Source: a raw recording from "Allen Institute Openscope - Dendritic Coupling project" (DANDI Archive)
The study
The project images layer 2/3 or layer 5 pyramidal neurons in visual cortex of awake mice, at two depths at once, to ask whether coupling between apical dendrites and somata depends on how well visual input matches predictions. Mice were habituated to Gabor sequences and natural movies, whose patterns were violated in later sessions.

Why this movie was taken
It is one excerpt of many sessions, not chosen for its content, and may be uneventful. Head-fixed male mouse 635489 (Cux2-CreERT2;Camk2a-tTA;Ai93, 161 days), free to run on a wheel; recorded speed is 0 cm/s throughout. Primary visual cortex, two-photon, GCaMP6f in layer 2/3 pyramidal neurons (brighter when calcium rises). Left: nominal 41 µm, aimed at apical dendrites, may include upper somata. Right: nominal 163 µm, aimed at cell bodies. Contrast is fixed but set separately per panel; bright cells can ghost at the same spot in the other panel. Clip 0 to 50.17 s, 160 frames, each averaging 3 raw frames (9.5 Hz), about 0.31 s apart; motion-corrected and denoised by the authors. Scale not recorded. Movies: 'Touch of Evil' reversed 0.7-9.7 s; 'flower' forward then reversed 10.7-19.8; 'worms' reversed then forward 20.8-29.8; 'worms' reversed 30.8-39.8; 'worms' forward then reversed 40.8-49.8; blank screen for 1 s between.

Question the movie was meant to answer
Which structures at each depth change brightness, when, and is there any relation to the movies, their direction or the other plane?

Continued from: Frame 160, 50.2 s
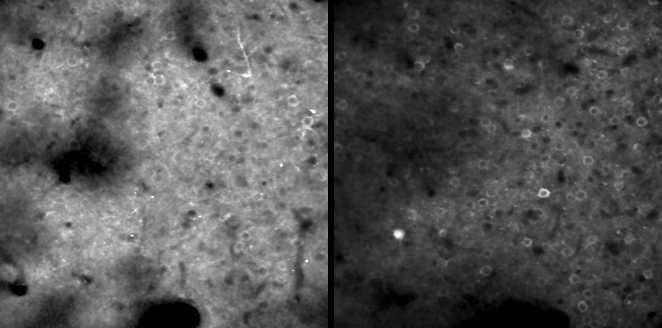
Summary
Layer 2/3 pyramidal neurons fire sparsely, and each spike burst admits calcium that GCaMP6f reports in soma and dendrites. Most cells stayed near rest while a few took brief turns, usually clearing calcium within about a second. This was broken by population surges: a sustained one from 10.7 to about 13 s, single-frame ones at 22.7 and 45.4 s when the neuropil of both planes brightened by 7 to 9%, and looser clusters near 16, 26, 42, 43.5 and 46.7 s. The filled deep neuron gave the largest event. It fired briefly at 15.1 s, stepped up at 26.2-26.5 s, filled its dendrites at 29.7-30.0 s and cleared thin branches first; its soma returned to its pre-burst brightness only near 42 s. Shallow activity included ringed upper layer 2 somata (12.3, 22.7, 41.3 s), brief dendrite-like segments and puncta, and an angled dendrite that flared with its side branches at 44.8 and 48.6 s. Several blank gaps were quiet, but individual cells still fired there.

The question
Answered partly. Deep somata and proximal processes, and shallow dendrites, puncta and some somata, clearly change brightness. Neuropil of the two planes rises and falls together throughout. No reliable relation to film or direction appears: activity rose around the expected turns at 15.25, 25.3 and 45.3 s, but with different delays, the last starting before the turn, and equal surges came without one. In another recording of this mouse, similar surges occurred before a blank screen. Coupling remains unproven. Signals exactly over bright deep cells, typically about 7% as strong, are probably ghosts. Three offset pairs are candidates, none with a visible trunk: the branches that rose and fell with the large neuron (29.3-31.9 s), a streak that rose with one deep neuron at 3.2, 8.2 and 26.2 s, and a crescent that rose with another at 15.8 and 35.7 s but not at 25.9 s. Many shallow events lack a deep partner, but their somata may lie outside the plane.

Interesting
First, the large neuron's calcium stepped up, held, then filled its dendrites abruptly while the mouse was still. Two days earlier, a filled cell in nearly the same place, probably this one, burst repeatedly and faded over seconds between bursts. So its bright soma is not simply constant overload; slow clearance in an indicator-loaded, unusually active cell is likely. Rare epileptiform events are reported in this genotype (1 of 7 mice) [PMC5604087], but those are population events. Targeted electrical recording, and comparison with cells expressing less indicator, would test this.

Second, the crescent stayed dark during one strong burst of its deep neighbour. If they are one cell, this resembles layer 5 neurons, where about 40% of somatic events fail to reach the tuft while nearly all tuft events appear in the soma [PMC6974354]. I am confident of the timing, unsure of the pairing. Tracing the tree and fast simultaneous imaging of trunk and soma would decide.

Third, the surges at 22.7 and 45.4 s lasted about one frame and lifted both planes. Shared input or arousal is likely; pupil and field-potential recording with repeated films would separate this from visual drive.

Fourth, thin branches lost signal before thick dendrites in three events (30.3, 45.4, 49.2 s). Faster clearance is likely, though thick processes may only seem slower because they are brighter or saturated. Unsaturated traces, with decay fitted against branch diameter, would decide.

